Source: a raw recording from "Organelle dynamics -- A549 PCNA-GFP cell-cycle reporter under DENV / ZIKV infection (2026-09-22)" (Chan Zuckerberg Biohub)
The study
A549 human lung adenocarcinoma cells, endogenously tagged with PCNA-GFP, were left uninfected or infected with Dengue or Zika virus at MOI 5 (70,000 cells seeded per well) and imaged live in 3D on the mantis label-free and light-sheet microscope. This is an uninfected control field, well C2; no virus was added.

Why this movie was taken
It is one of 28 control fields, collected for comparison with 28 Dengue (C3) and 28 Zika (C4) fields. It was not chosen for any event. Left panel: PCNA fluorescence in white, a reporter of DNA replication foci and S phase. Right panel: label-free phase of the same field, one plane. 91 frames, 30 min apart, from 3 to 48 h after the other wells were infected; 0.227 µm per pixel. The fluorescence is a projection that may not span the cells' whole depth, reduced in size and shown at gamma 0.55 with fixed contrast; the brightest parts can saturate. Bleaching, drift and focus are uncorrected. Fields of one well may overlap, so they are not independent replicates.

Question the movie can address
Without infection, how do the PCNA signal's pattern and brightness, and the cells' shape, division, number and survival, behave over about 45 h?

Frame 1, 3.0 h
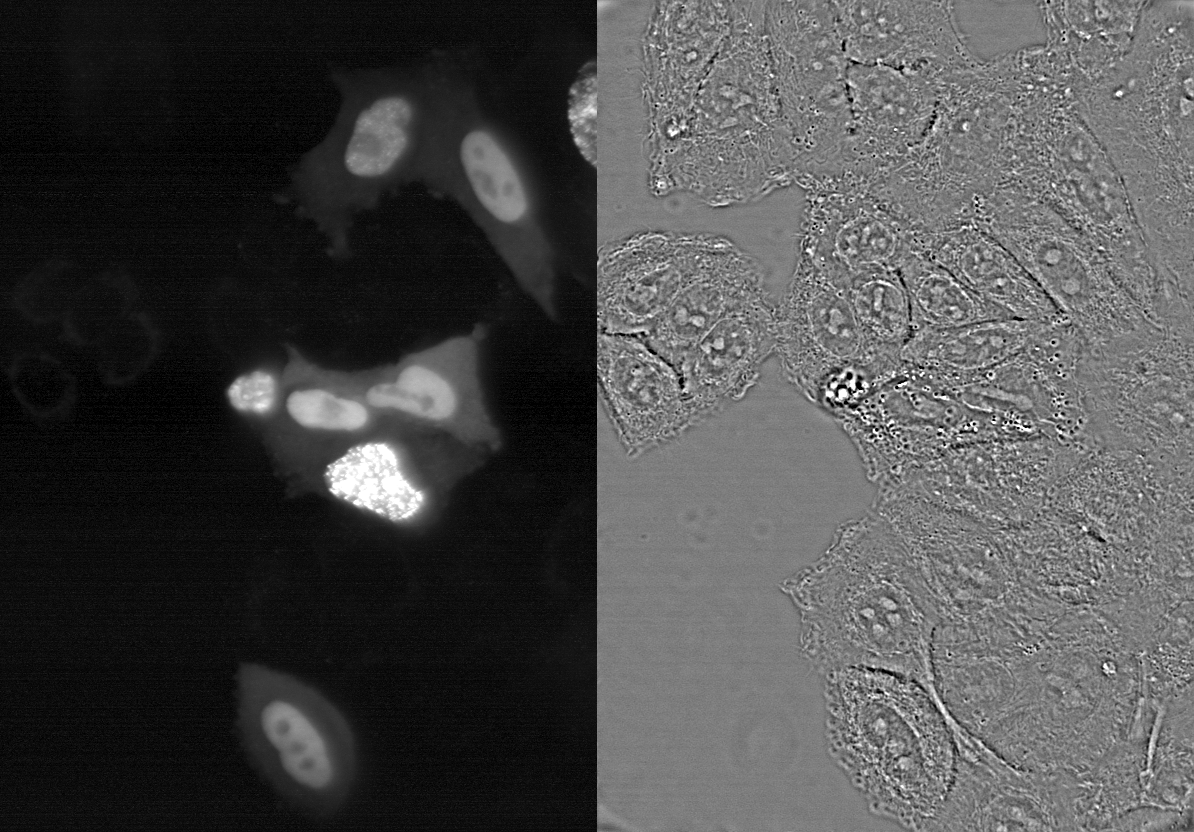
These are A549 lung adenocarcinoma cells, growing as a spreading epithelial sheet with a free edge and open substrate still to occupy. PCNA is the ring-shaped clamp that tethers DNA polymerases to their template. In cycling cells it is known to be diffuse in the nucleus and excluded from nucleoli in G1 and G2, then to gather into foci at replication sites during S phase, so the tag on it reports where each cell is in its cycle. With no virus added, this field shows the baseline of cycling, division and survival.

The cells are unsynchronised. One central nucleus is packed with intense PCNA foci, so it is replicating DNA, as is another partly in view at the field's border; an upper nucleus has finer, weaker puncta, probably also S phase. Several others hold smooth PCNA around dark nucleoli, which fits G1 or G2 but cannot separate them. Two such nuclei lie close together and may be recent sisters or share one cell. Most cells in the phase view have little or no detectable PCNA-GFP, so the reporter follows only a minority. Beside the central group, a small, rounded, coarsely granular body carrying clumped signal is probably a dying or dead cell. The surrounding cells are flat, with intact nuclei and prominent nucleoli.

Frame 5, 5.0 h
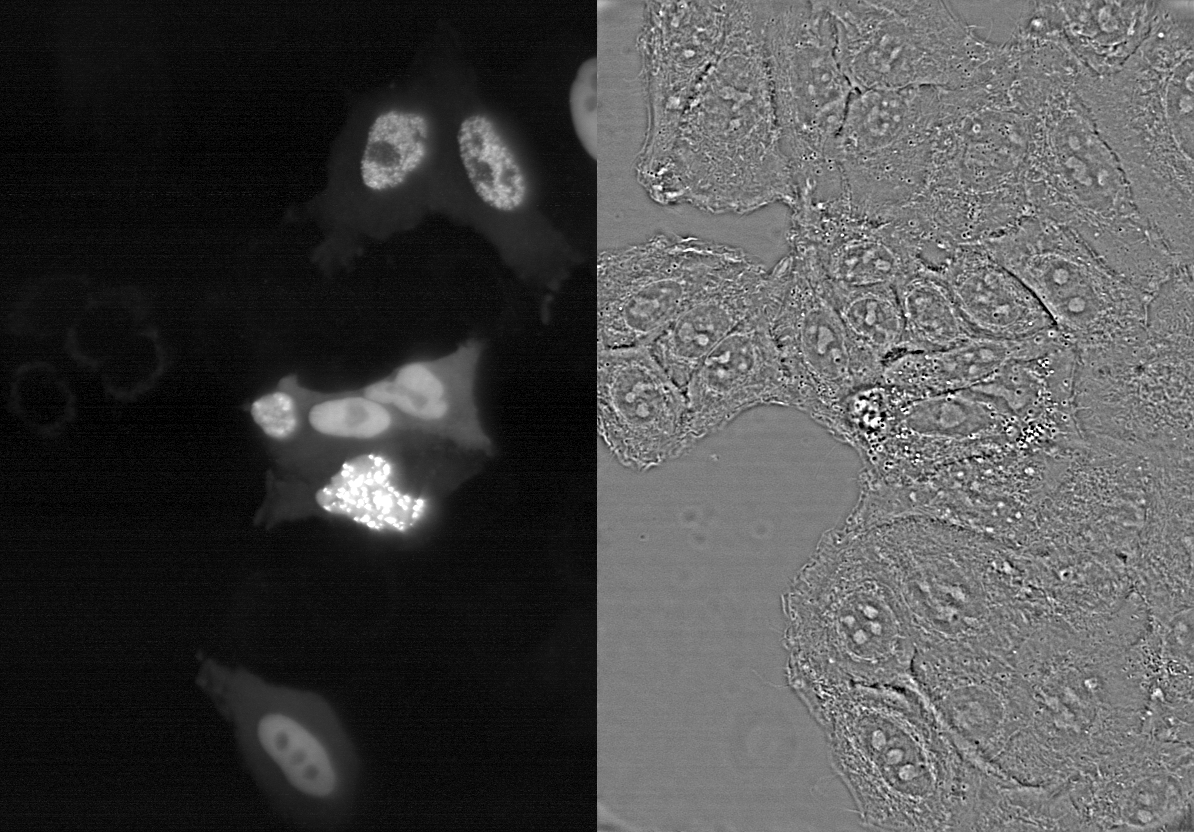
The cycling cells are crossing into, through and out of S phase on their own schedules. The elongated upper nucleus, smooth until 3.5 h, fills with PCNA foci by 4.0 h, so the cell has passed from G1 into S, which settles its earlier ambiguity. In its neighbour, faint puncta become distinct foci by 3.5 h, so that cell was just starting replication. Such close timing suggests sister cells, though their division was not seen.

In the bright central nucleus, the crowded foci resolve into fewer, larger clusters with clear nucleoplasm between them. This fits progress toward late S, when clustered heterochromatic domains are known to replicate. The nucleus at the border loses its foci between 4.5 and 5.0 h; if it is the same nucleus, it has finished S and unloaded PCNA into a diffuse G2 pool.

The other smooth nuclei hold their state. The lowest reporter cell remodels its protrusion, and the granular rounded body persists without breaking up further.

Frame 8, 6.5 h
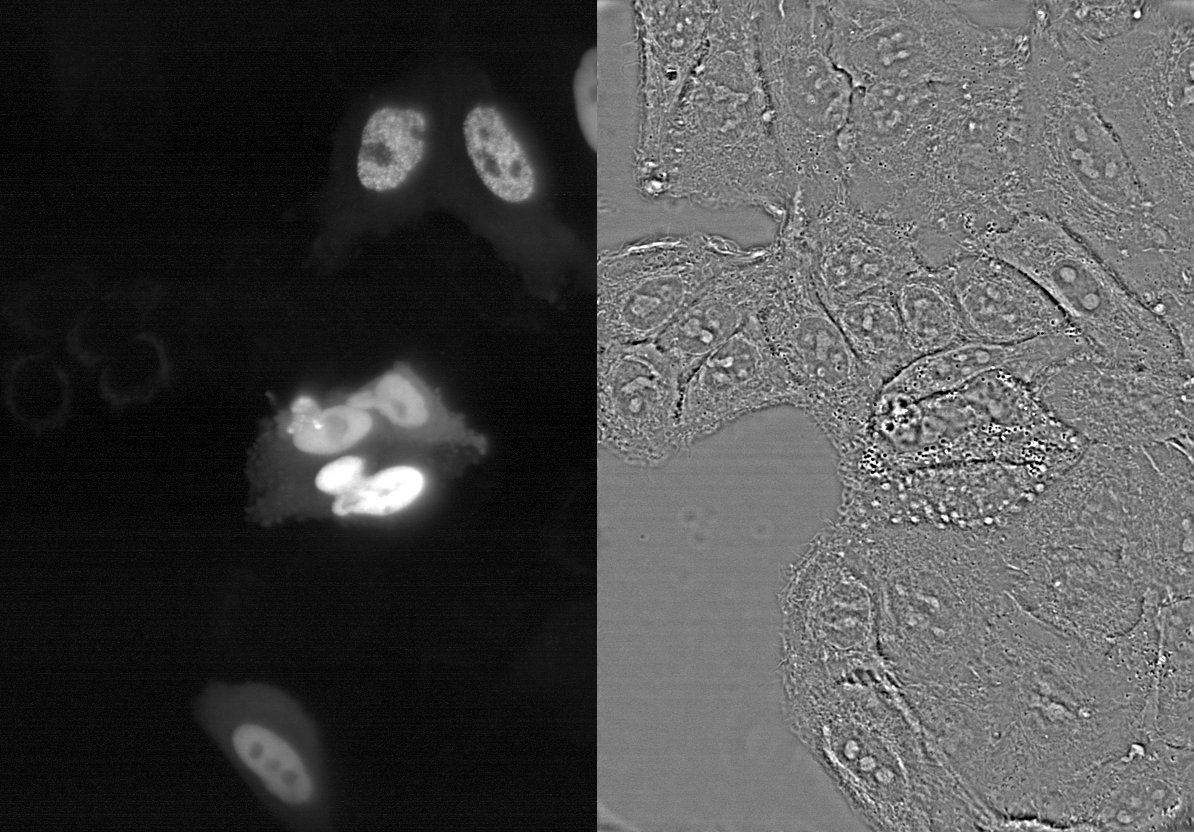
The bright central cell finishes replicating its DNA and passes from late S into G2. Its clustered PCNA foci shrink to a few remnants at 5.5 h and are gone by 6.0 h, leaving an intense, even pool in a deeply lobed nucleus. This fits clamps being unloaded from finished DNA into the nucleoplasm, although saturation could hide weak last foci. The cell has not rounded or condensed its chromatin, so the lobes are not evidence of division; they may be an irregular nucleus or overlapping nuclei.

The two upper cells still carry fine foci around dark nucleoli, so they remain in S. The lowest reporter cell draws in its narrow protrusion and spreads a broader edge, without starting replication.

The dying body, compact until 6.0 h, breaks into pieces by 6.5 h against the neighbouring smooth nucleus, with vacuole-like structures there in phase. The neighbour is probably engulfing it, as epithelial cells are known to do with apoptotic remains, but fragments lying on top would look similar.

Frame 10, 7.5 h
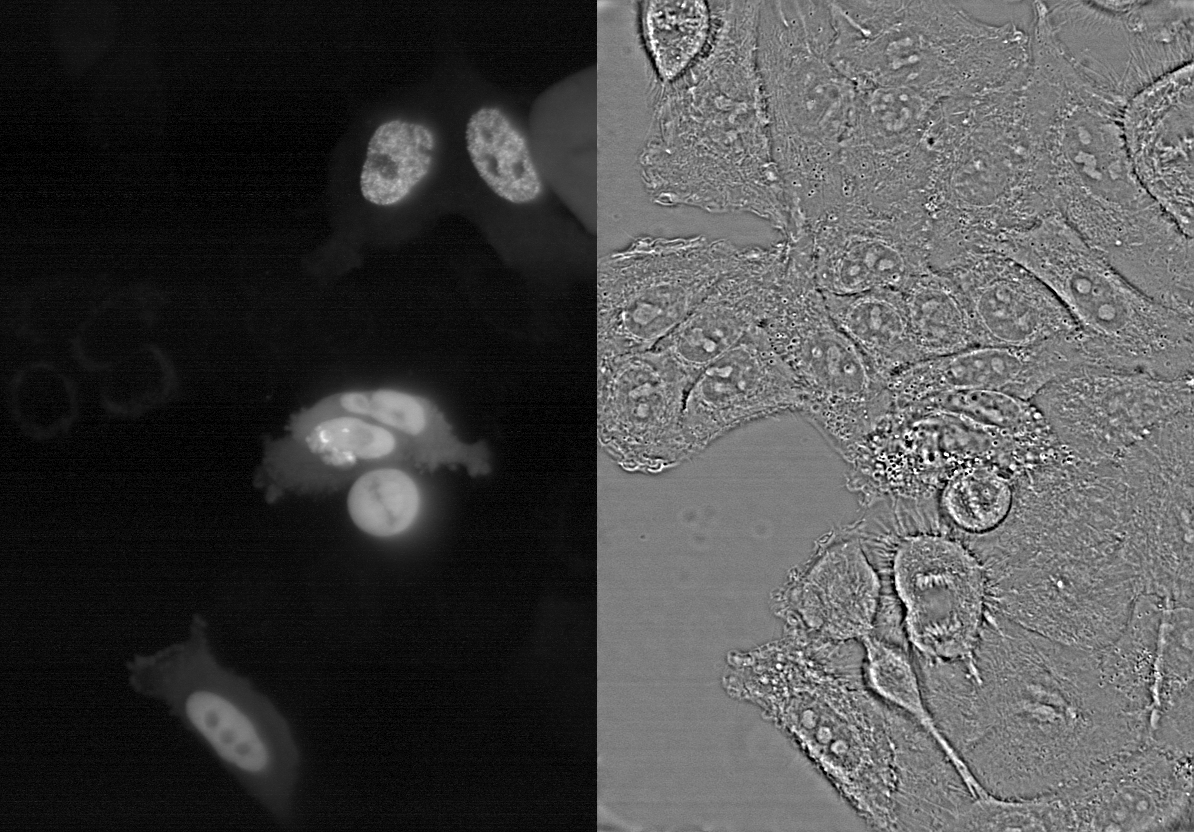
Two reporter cells enter mitosis, confirming the earlier reading that they had finished S. The bright central nucleus is still interphase-like at 7.0 h; by 7.5 h its cell has rounded, and PCNA fills it except for a dark, slightly irregular bar. The envelope has broken down, mixing the nuclear pool into the cytoplasm and dimming it, while condensed chromosomes, probably near metaphase, exclude it. Its apparent G2 is about 1.5 h, perhaps less if saturation hid late foci. The border cell also swaps its bright nucleus for a dim, cell-wide signal as it rounds in phase, about 2.5 h after losing its foci.

Nearby, a cell without detectable reporter is in anaphase, with two separated chromosome sets and retraction fibres still anchoring it.

The upper pair stays in S while both nuclei enlarge. Their foci, sharpest just after onset, have become finer and lower in contrast, which fits the many small, dispersed sites of early S rather than any advance toward late clusters. The dying body's fragments remain with the neighbouring nucleus as its cell reshapes, favouring engulfment without proving it.

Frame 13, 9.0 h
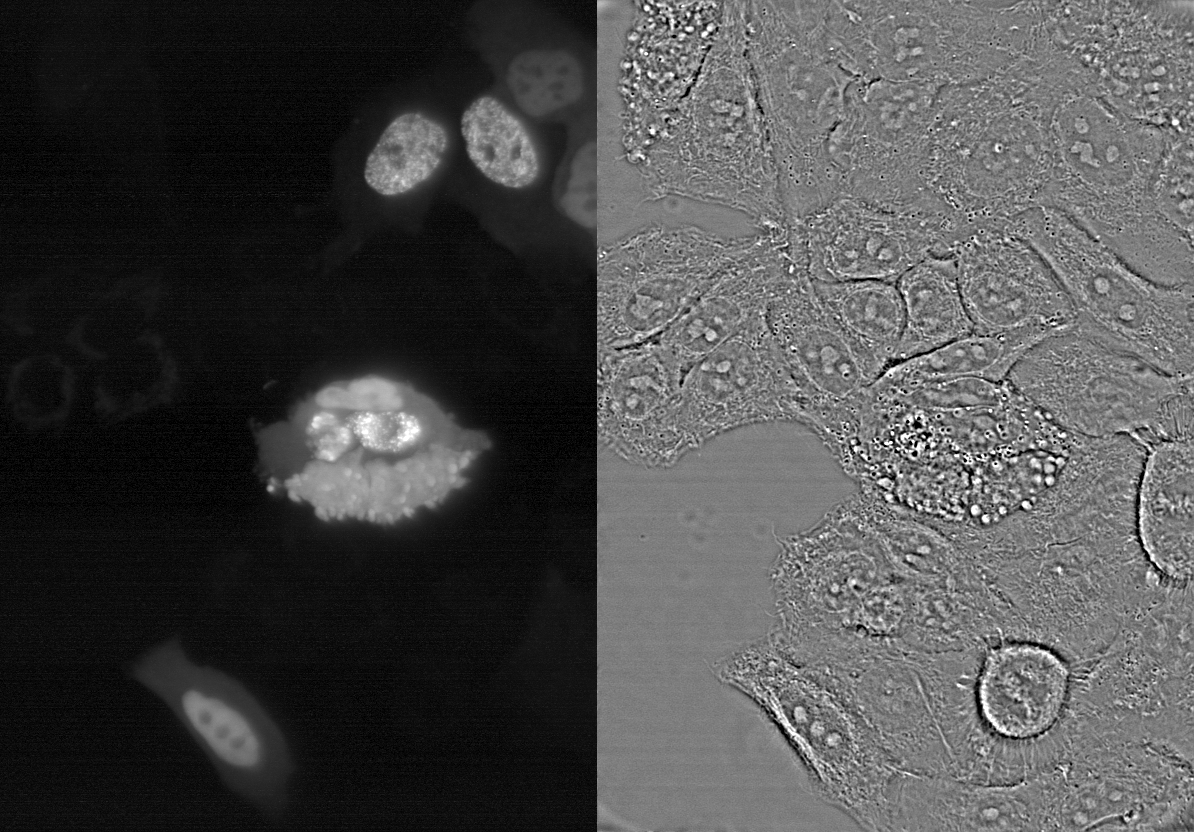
Both reporter cells finish mitosis, but their daughters recover differently. The border cell's division yields two spread cells whose PCNA is back in smooth nuclei with dark nucleoli by 8.5 h, so they have rebuilt their envelopes, resumed import and entered G1. The central cell splits into two blebbing daughters by 8.0 h, which flatten side by side. At 9.0 h their PCNA still fills the cells and bright surface knobs, with no distinct nuclei. Nuclear reassembly may be slow, or thick, bright cytoplasm may hide it.

Beside them, the smooth nucleus next to the dying body becomes crowded with intense foci between 8.5 and 9.0 h. This probably marks S-phase entry, although the coarse pattern leaves overlying debris or a stress response possible. The body's remains regather into a compact mass without clearing.

The upper pair remains in S, about 5 h after its foci appeared. The non-reporter anaphase cell has divided and flattened, while two others round up, probably for mitosis.

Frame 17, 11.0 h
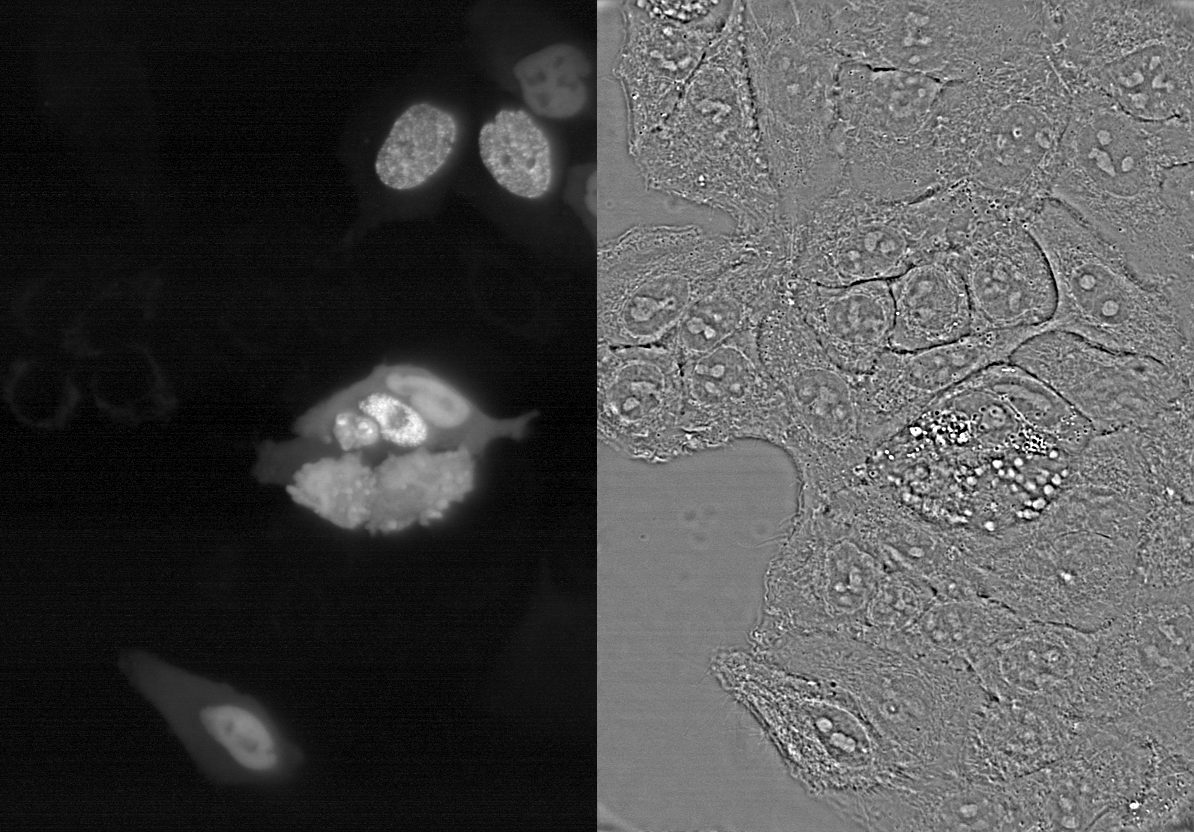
The central cell's daughters still have not recovered from division, at least 3 h after separating. PCNA fills both bodies with no distinct nuclei, surface knobs persist, and a clearer cleft parts them by 11.0 h. Nearby, a rounded non-reporter cell splits by 9.5 h, and its daughters are flat with visible nuclei by 10.5 h, confirming that mitosis. The contrast makes abnormal mitotic exit or early death more likely for the central pair, although thick cytoplasm could still hide nuclei.

Beside them, the focus-filled nucleus keeps an intact outline and dark nucleolus as it turns with its cell. That favours genuine S phase over debris or nuclear collapse. The dying body stays compact beside it; its clumps weaken slightly without clearing.

The upper pair remains in S, about 7 h after foci appeared. Their foci look finer and more even still, with no late-S clusters, so a long early phase of dispersed replication continues. The lowest reporter cell regrows a tapered protrusion without replicating, while neighbours spread further into the open substrate.

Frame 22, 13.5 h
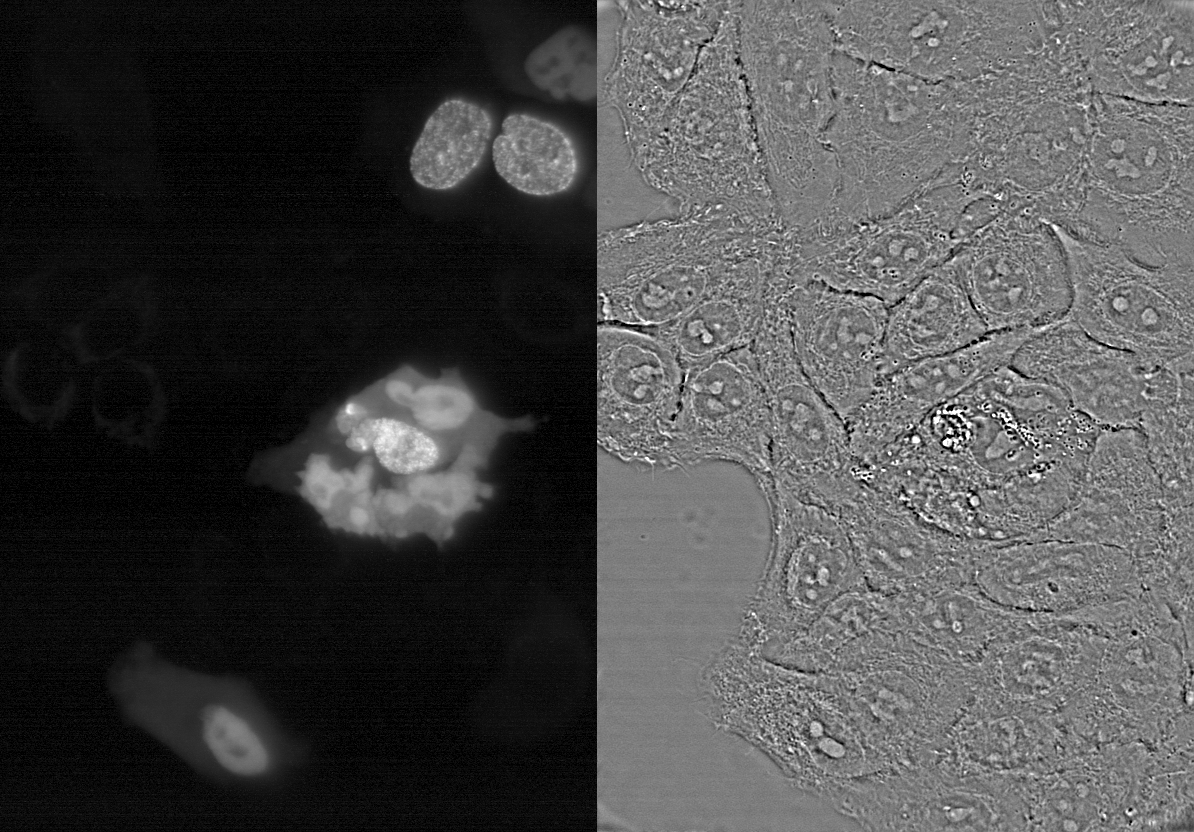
The central pair recovers from its prolonged post-mitotic blebbing. By 11.5 h the daughters' surface knobs are being replaced by angular, spreading edges, and the refractile blebs in phase largely subside, so their cortex is relaxing and adhesion returning. This weakens my suggestion of early death. By 13.5 h brighter rounded patches stand out within both bodies, perhaps nuclei reimporting PCNA, possibly misshapen or fragmented, but no outline is clear enough to confirm this.

The upper pair probably advances to mid S: PCNA foci now line the nuclear rim and gather in interior patches as the nuclei enlarge, about 9.5 h after foci appeared. Peripheral heterochromatin is known to replicate at this stage. The central focus-filled nucleus also enlarges while replicating.

Beside it, the dying body breaks into smaller pieces with one concentrated bright cap, amid vacuoles in phase, which fits digestion after engulfment. The smooth nucleus above shows a distinct side lobe. The lowest reporter cell replaces its tapered protrusion with a broad lamella, still without replicating.

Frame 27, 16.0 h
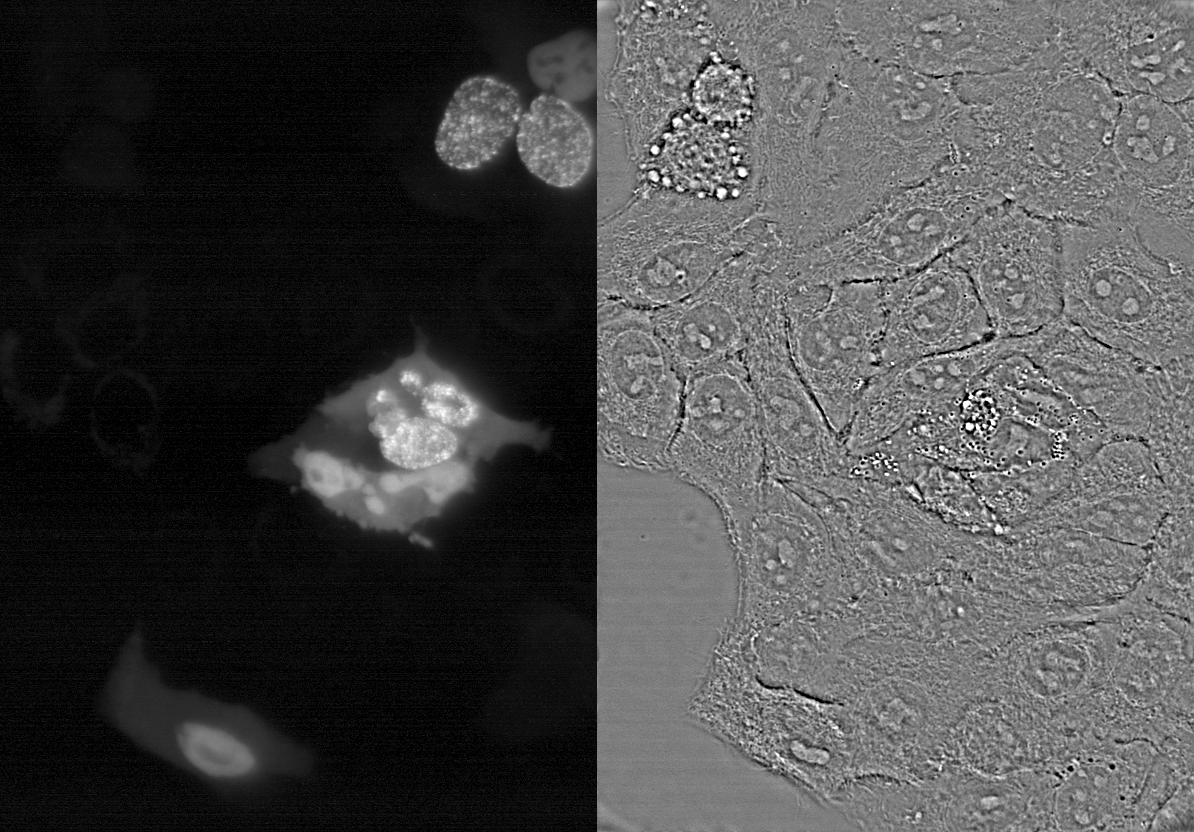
The lobed nucleus above the central replicating one starts S phase. Its PCNA is smooth at 14.0 h, shows faint puncta at 14.5 h and has condensed into bright foci by 15.0 h. The side lobe gains foci at the same time, so it holds replicating DNA, either as a lobe or as a micronucleus able to import PCNA. Its close neighbour entered S about 5.5 h earlier; because nuclei sharing cytoplasm usually replicate together, this argues against the two being in one cell.

The central post-mitotic pair now shows brighter nucleus-like bodies with dark nucleoli, supporting restored import and G1. Extra rounded patches leave misshapen or fragmented nuclei possible.

The upper pair's foci become sparser and more clustered, especially in one nucleus, suggesting approach to late S about 12 h after onset. The lowest cell still does not replicate.

A cell near the free edge, with barely detectable reporter, is contracted but not yet round at 15.0 h, spherical at 15.5 h and two blebbing bodies by 16.0 h. This is probably division, though apoptotic blebbing remains possible until they spread.

